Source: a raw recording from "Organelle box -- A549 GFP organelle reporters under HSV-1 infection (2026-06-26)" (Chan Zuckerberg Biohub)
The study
Live A549 human lung adenocarcinoma cells, each well carrying one GFP-tagged organelle marker, are left uninfected or infected with mCherry-tagged herpes simplex virus 1 (HSV-1) at MOI 3 and imaged on a spinning-disk confocal.

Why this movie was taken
It is one of 32 infected fields (wells B4 and C4) filmed with this marker, alongside 9 uninfected fields (well A4), to record an organelle reporter during infection. It was not chosen for what it shows. This is infected well C4. Top left: GFP-tagged ACTB (actin cytoskeleton), a maximum projection that may not span the cells' depth. Top right: label-free phase reconstructed from brightfield, one plane. Bottom left: the virus's mCherry, a signal that fills infected cells, one plane. Bottom right: Hoechst (DNA), one plane. Seven frames, at 0, 3, 6, 9, 12, 15 and 18 h after virus was added; 0.352 µm per pixel. Cells can move, divide or detach unseen between frames. Fluorescence is shown at fixed contrast with gamma 0.7, and the brightest parts can saturate. Bleaching, drift and focus are uncorrected. Fields of one well may overlap and are not independent replicates.

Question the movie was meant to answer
What, if anything, changes in the actin reporter, cell shape, nuclei and viral mCherry signal over 18 h after virus is added, and when?

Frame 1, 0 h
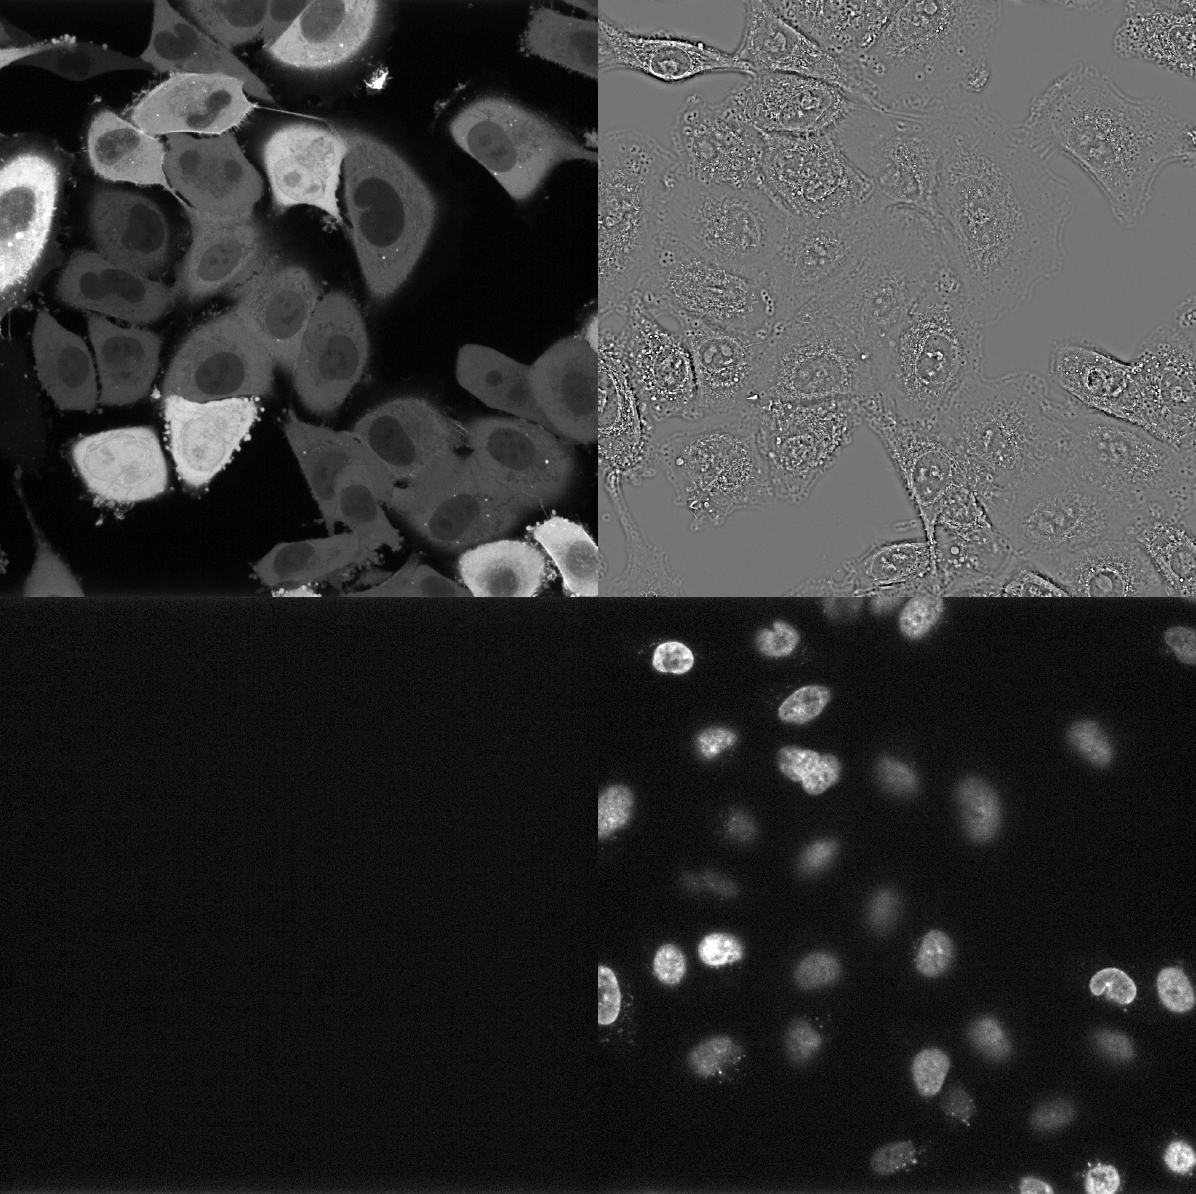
A549 cells are flat, adherent lung epithelial cells whose shape depends on actin cycling between soluble monomers and filaments that support the cortex, protrusions and adhesions. HSV-1 fuses its envelope with the cell, releases a capsid that travels along microtubules, and delivers its DNA to the nucleus, where viral genes are expressed in a cascade. The experiment asks whether, and when, that takeover disturbs actin, cell shape and nuclei. At MOI 3, about 95% of cells should be infected if infectious particles land at random.

At 0 h the cells look uninfected: no mCherry is detectable, as expected before viral gene expression. The cells form a loose, gapped sheet, and phase shows thin lamellae spreading around granular cell centres. GFP-actin is mostly diffuse in the cytoplasm and lower in most nuclei, so much of it is probably monomer. Filament-rich structures stand out only locally, at some cell borders and thin processes, and stress fibres are not obvious. Expression varies widely; several of the brightest cells carry signal into the nucleus and have knobbly edges, perhaps an effect of overexpression, so pre-existing blebs cannot be credited to virus. Hoechst shows interphase nuclei, some indented or lobed, with textured chromatin; the blurred ones probably lie outside the focal plane.

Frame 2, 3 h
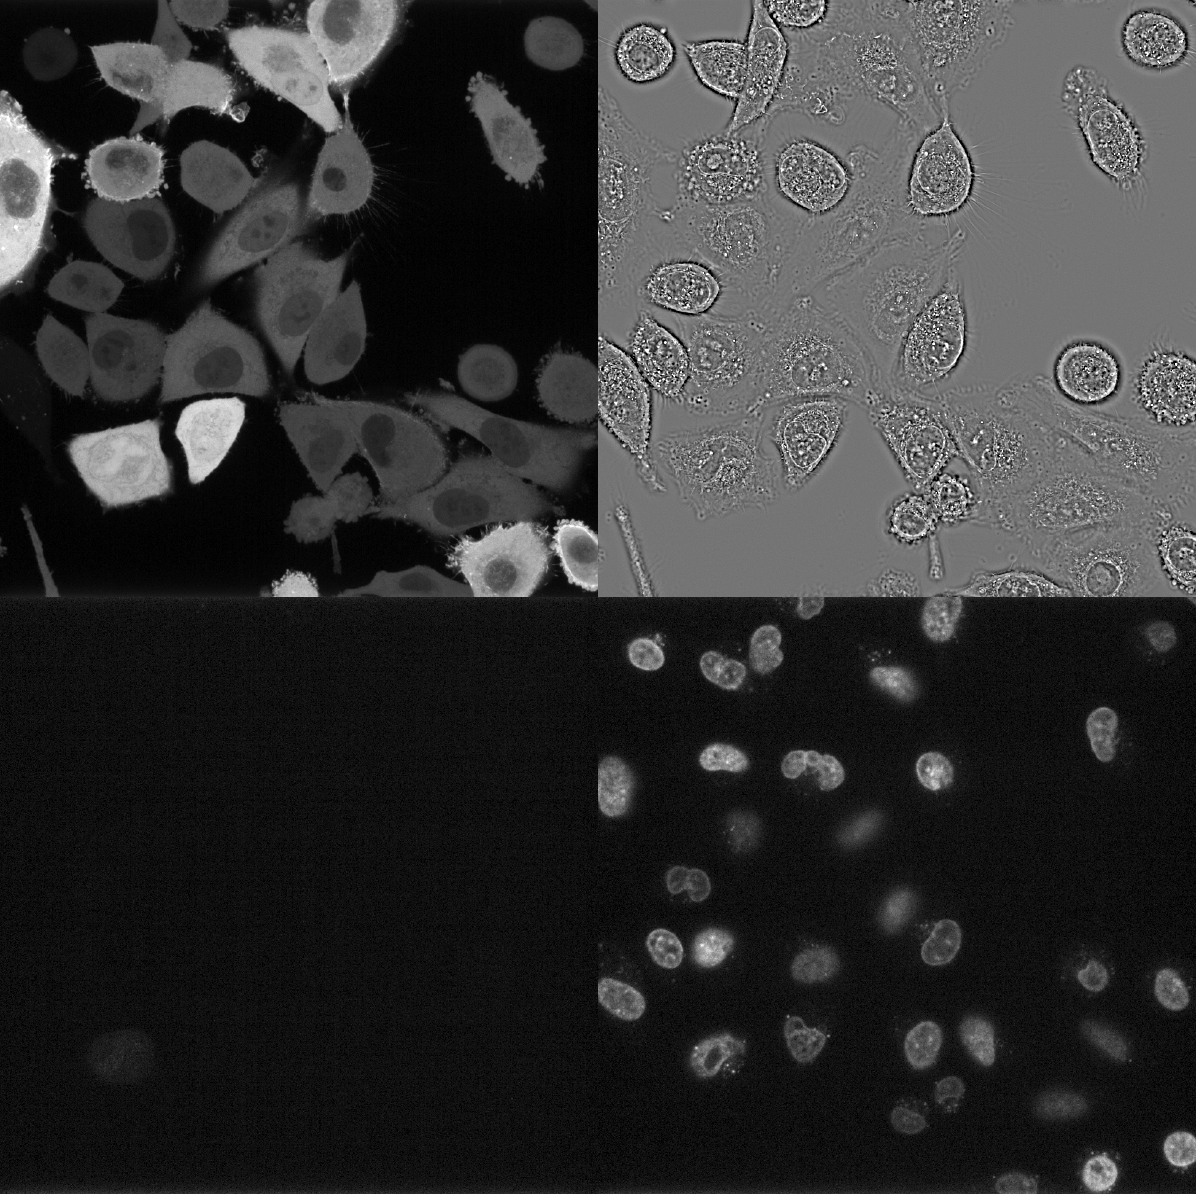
Many cells have pulled in their margins and rounded up, the first clear change and one that precedes detectable mCherry in all but one of them. A large, spread cell near the upper centre is now compact and trails fine radial GFP-actin fibres, probably retraction fibres left at old adhesions. Others are round with blebbed or spiky edges, while several neighbours stay flat. Their Hoechst-stained nuclei lack condensed mitotic chromosomes, arguing against division. Actomyosin contraction with loosened adhesion would explain this. Over the same three hours uninfected fields spread slightly, while cells here shrink from covering about 65% of the field to 52%, and other infected fields round too. Imaging alone is therefore an unlikely cause; virus, or something in the inoculum, is likelier, though the controls come from a single well.

One strongly GFP-actin-positive cell has faint mCherry centred on its nucleus. It had none at 0 h and its equally bright neighbour has none now, so early viral expression is likelier than GFP bleed-through. Its DNA surrounds a dark centre, possibly an early replication compartment but perhaps a nucleolus. That neighbour lost its blebs, showing they can be reversible. Sharper nuclear rims may partly reflect nuclei rising into focus.

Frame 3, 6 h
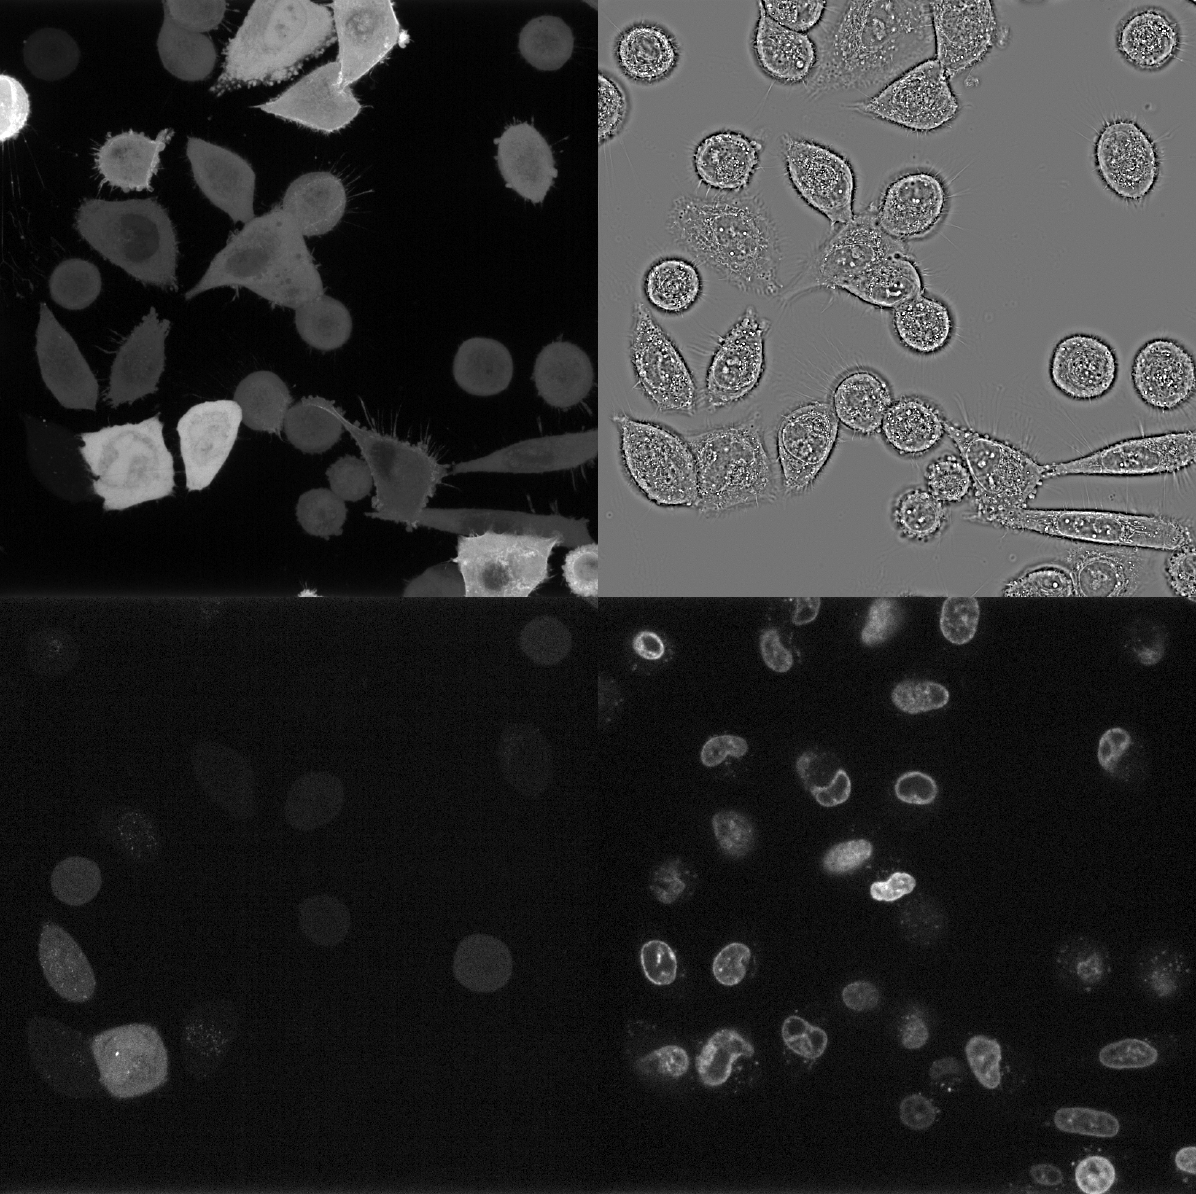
The virus programme is now showing: about 14 of some 34 nuclei lie in mCherry-positive cells, several only faintly. Signal is strongest in the cell that lit first, where it now reaches beyond the nucleus. Its equally GFP-bright neighbour has only specks and a faint haze, which again argues against bleed-through. Specks in a few cells could be virus, aggregates or autofluorescence.

In several mCherry-positive cells, Hoechst DNA lies as a rim or crescent around a dark interior. In other HSV-1 infections, growing replication compartments push chromatin outward (PMC6832731), so this is probably the same. The first cell's DNA-poor area is now broad, making a nucleolus alone less likely.

Cells keep contracting, and the loose sheet has broken into separate round or spindle cells covering only about 37% of the field, whereas uninfected sheets have kept spreading to about two thirds. Fine GFP-actin fibres trail from shrunken cells, marking lost footing. Yet the strongest mCherry cell stays flat while some round cells show none, so mCherry level does not predict rounding; an effect of entry or of expression too early to detect remains possible. Thickened cytoplasm may hide nuclear GFP-actin contrast in the projection.

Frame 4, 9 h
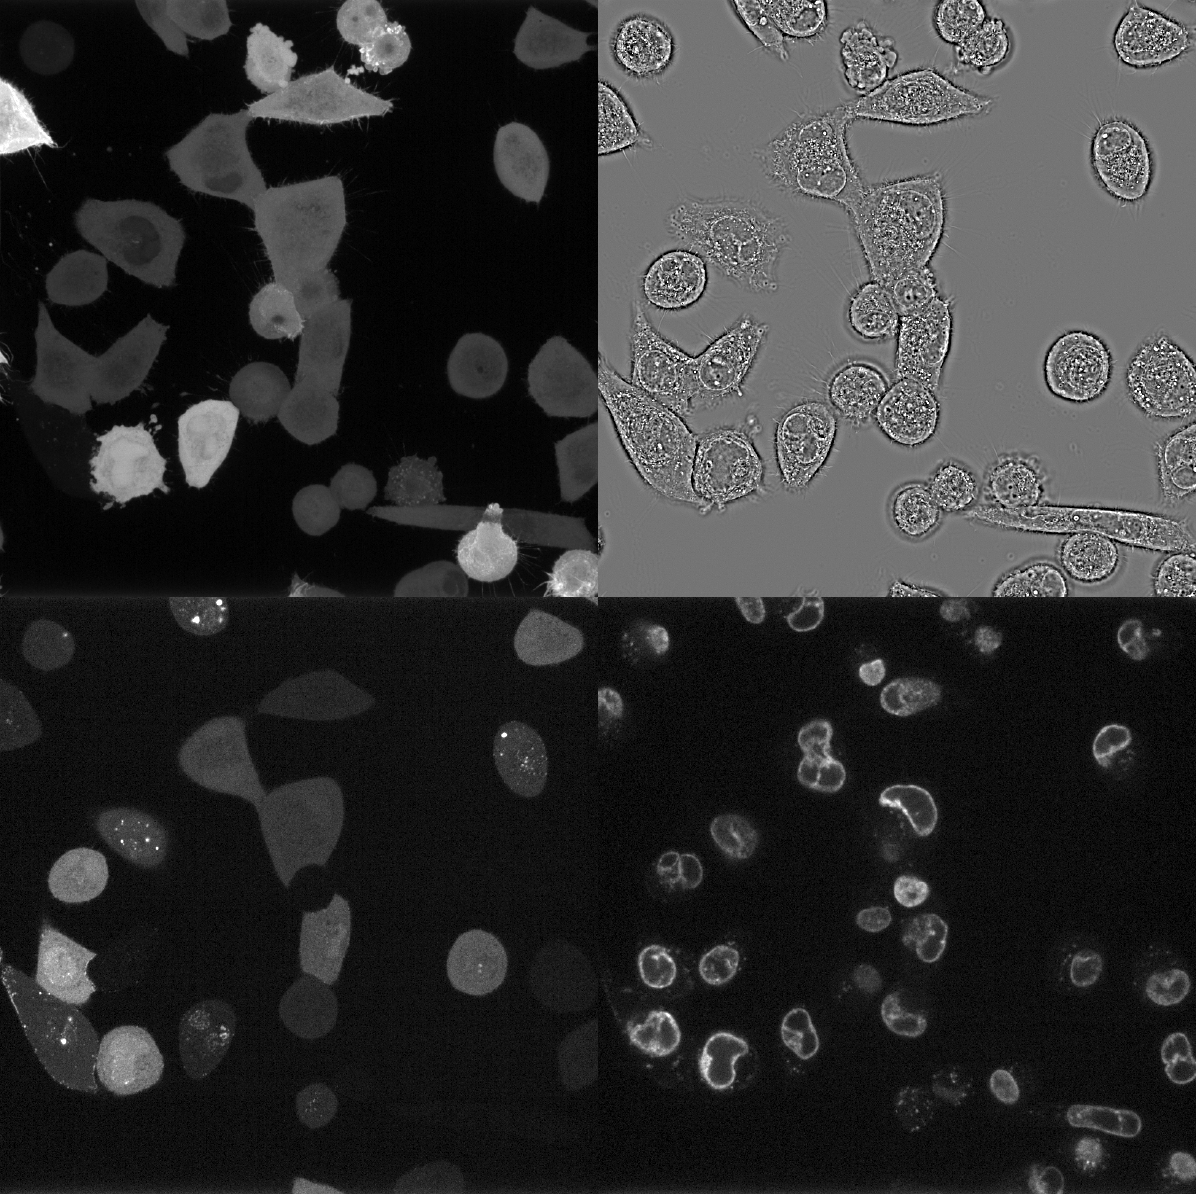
Viral expression has spread widely: about 24 of 34 nuclei now lie in mCherry-positive cells, mostly brighter than at 6 h, though levels differ sharply even between touching cells, probably because entry and early gene expression vary in timing. Bright specks in several cells could be virus assemblies or aggregates.

Rounding is partly reversible in individual cells. Several round cells, including mCherry-positive ones, have regained angular edges, and some have joined into chains, implying that actin can still rebuild protrusions and adhesion. The population has not recovered: cells still cover only about 35% of the field, while uninfected sheets have spread to roughly 72–75%. Respreading by some cells is offset by collapse in others.

The first mCherry cell has drawn in to a ragged, blebbed edge, but so have GFP-bright cells with no clear mCherry. One of these has a small, bright nucleus, perhaps dying; actin overexpression or infection without detectable mCherry could contribute.

More mCherry-positive nuclei show DNA rims or crescents, and the first cell's DNA now encloses a large dark interior, strengthening the replication-compartment reading.

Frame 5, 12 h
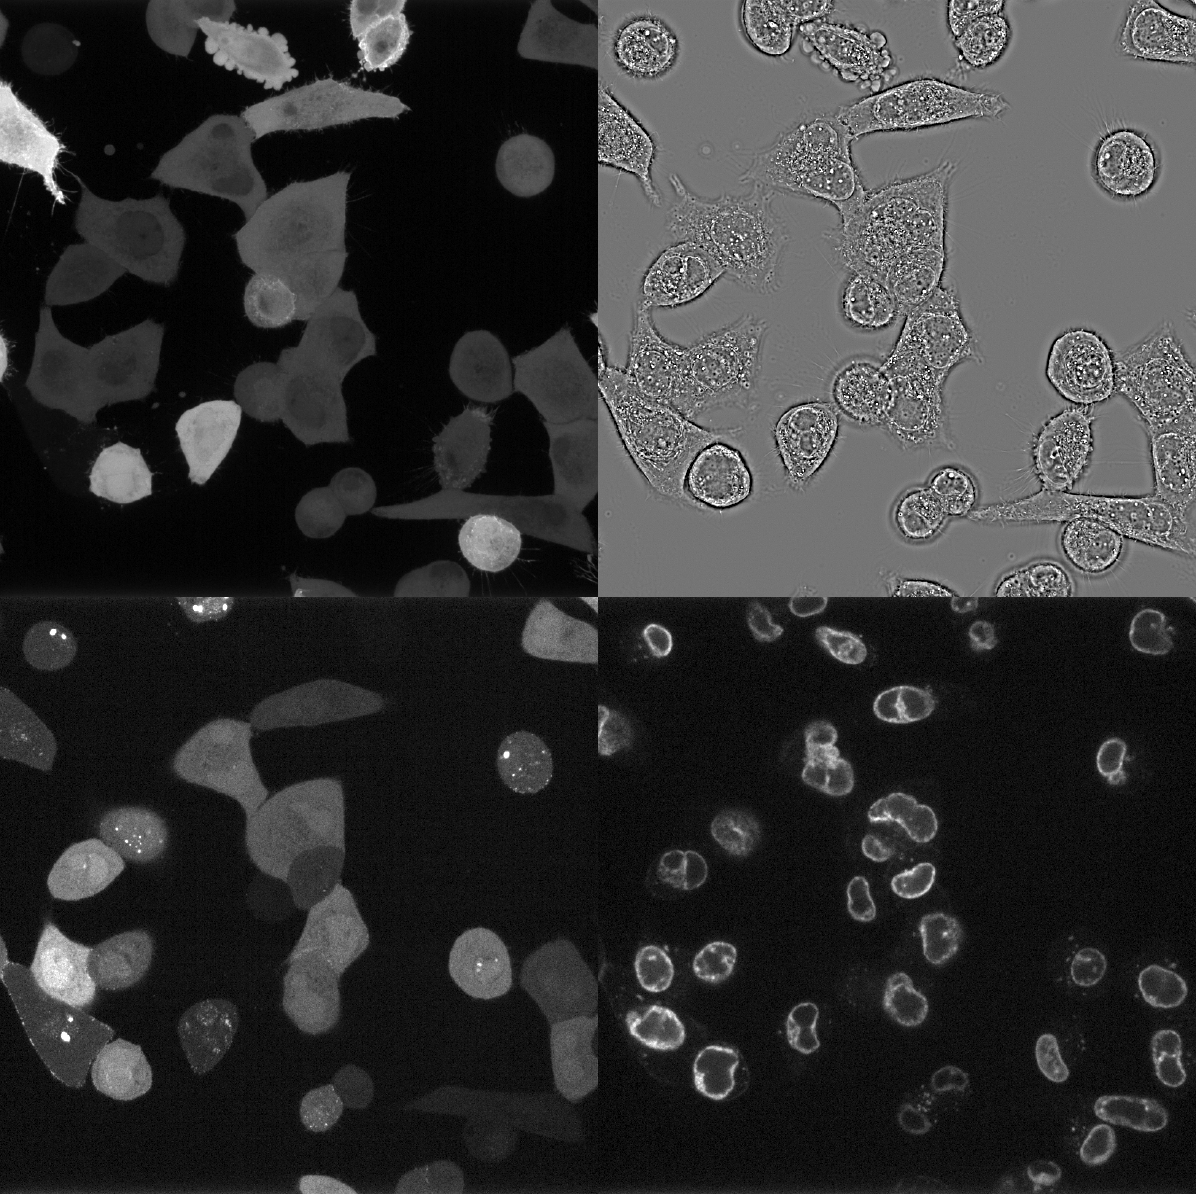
Viral expression has now reached nearly every cell, about 30 of 32 nuclei, without shutting down the ability to spread. mCherry has risen in most cells positive at 9 h, though the first one has levelled off. It has appeared in late ones, including round cells in the central chain, and climbed steeply in the barely positive partner in the left-hand pair; the uneven timing continues. Several mCherry-positive cells flatten further: chain members that were rounded now have angular edges and broader contacts, so their actin is still building protrusions. The gain is small overall, since cells cover about 38% of the field against 74–79% in uninfected sheets.

Others go the opposite way. The first mCherry cell has lost its blebs and become compact and nearly smooth, and a speckled oval cell has rounded, perhaps later viral effects. The GFP-bright cell I thought might be dying now has large blebs but a bigger, less condensed nucleus and no clear mCherry, which weakens that reading.

Rimmed nuclei with dark interiors are now common. In the large central cell, mCherry is slightly brighter over the kidney-shaped nucleus, probably viral protein gathering there. A second, smaller nucleus lies within the same mCherry-filled outline, so the cell may be binucleate, fused or overlapped by a neighbour.

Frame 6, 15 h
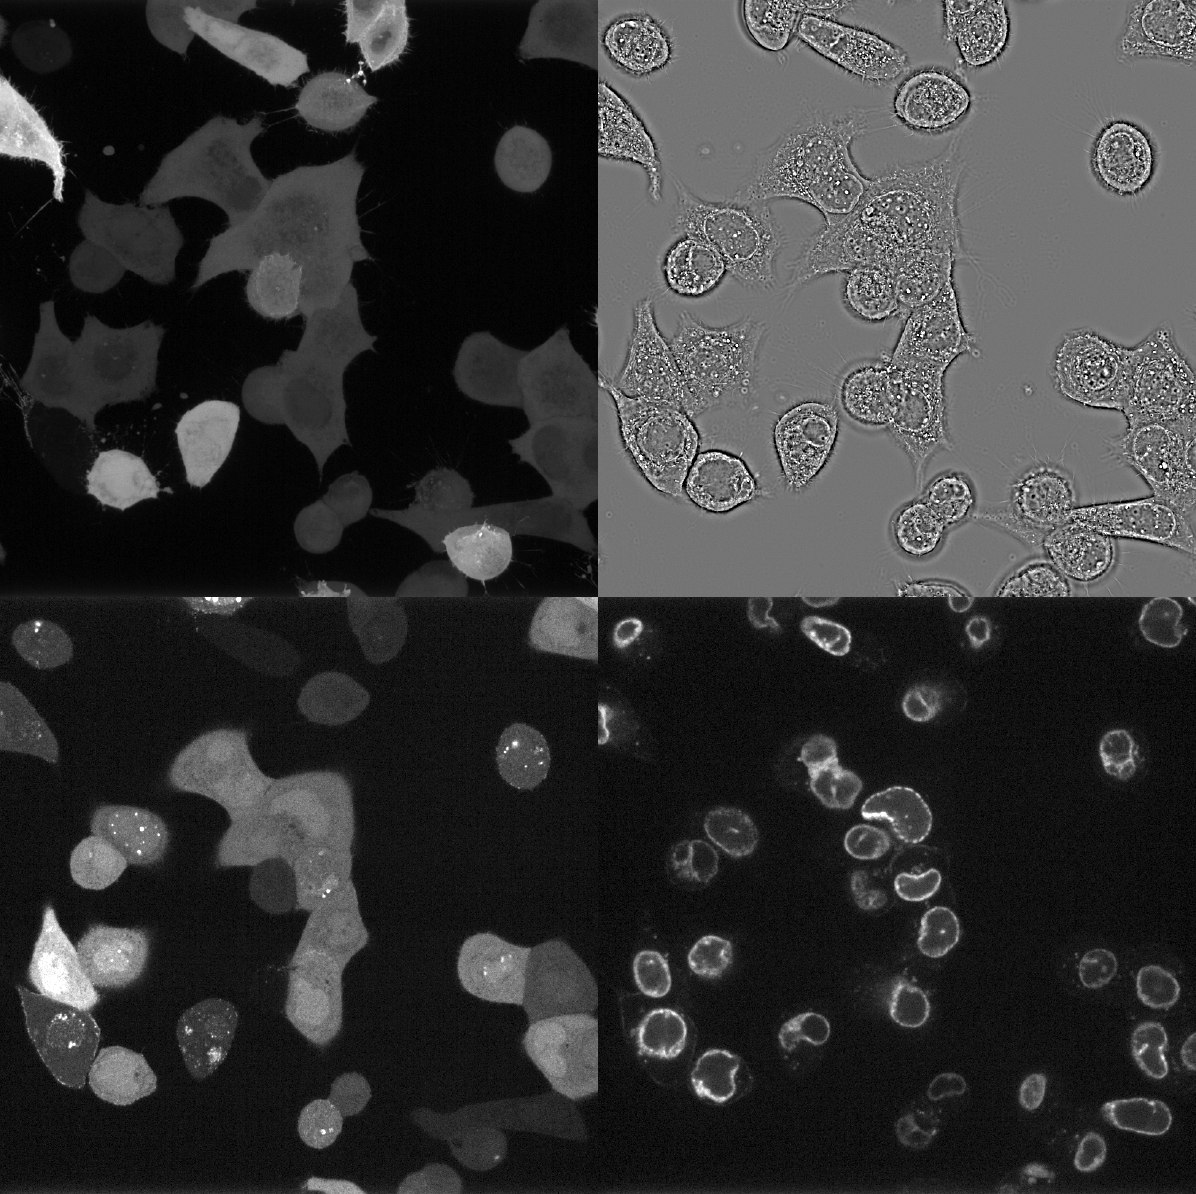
Infection continues to advance without forcing one cell shape. Late cells are joining in: the GFP-bright blebbing cell has become a smooth spindle with its first faint mCherry, so its blebs were reversible and it was not dying. Viral signal has also risen sharply in the lower cell beside the large central one.

Actin still works in both directions. The large central cell has pushed out a broad new corner, and a round mCherry-positive cell has flattened against its right-hand neighbour. Meanwhile the long upper cell has contracted to an oval trailing retraction fibres, despite only modest mCherry. The first mCherry cell has regained a ragged edge and a short process, so its smooth shape at 12 h was not an endpoint.

In a flat, speckled cell on the left, GFP-actin has lost its nuclear exclusion: the nucleus measured about 0.7 of the cytoplasm at 12 h and now matches it. The more strongly mCherry-positive pair below keeps dark nuclei, so mCherry level alone does not set this.

Nuclear mCherry enrichment is clearer: in the central cell it fills the DNA-rimmed, kidney-shaped nucleus. Specks have multiplied in one shrinking left-hand cell, many lying along the inner side of its DNA rim, so they are probably inside the nucleus, perhaps viral assemblies or aggregates.

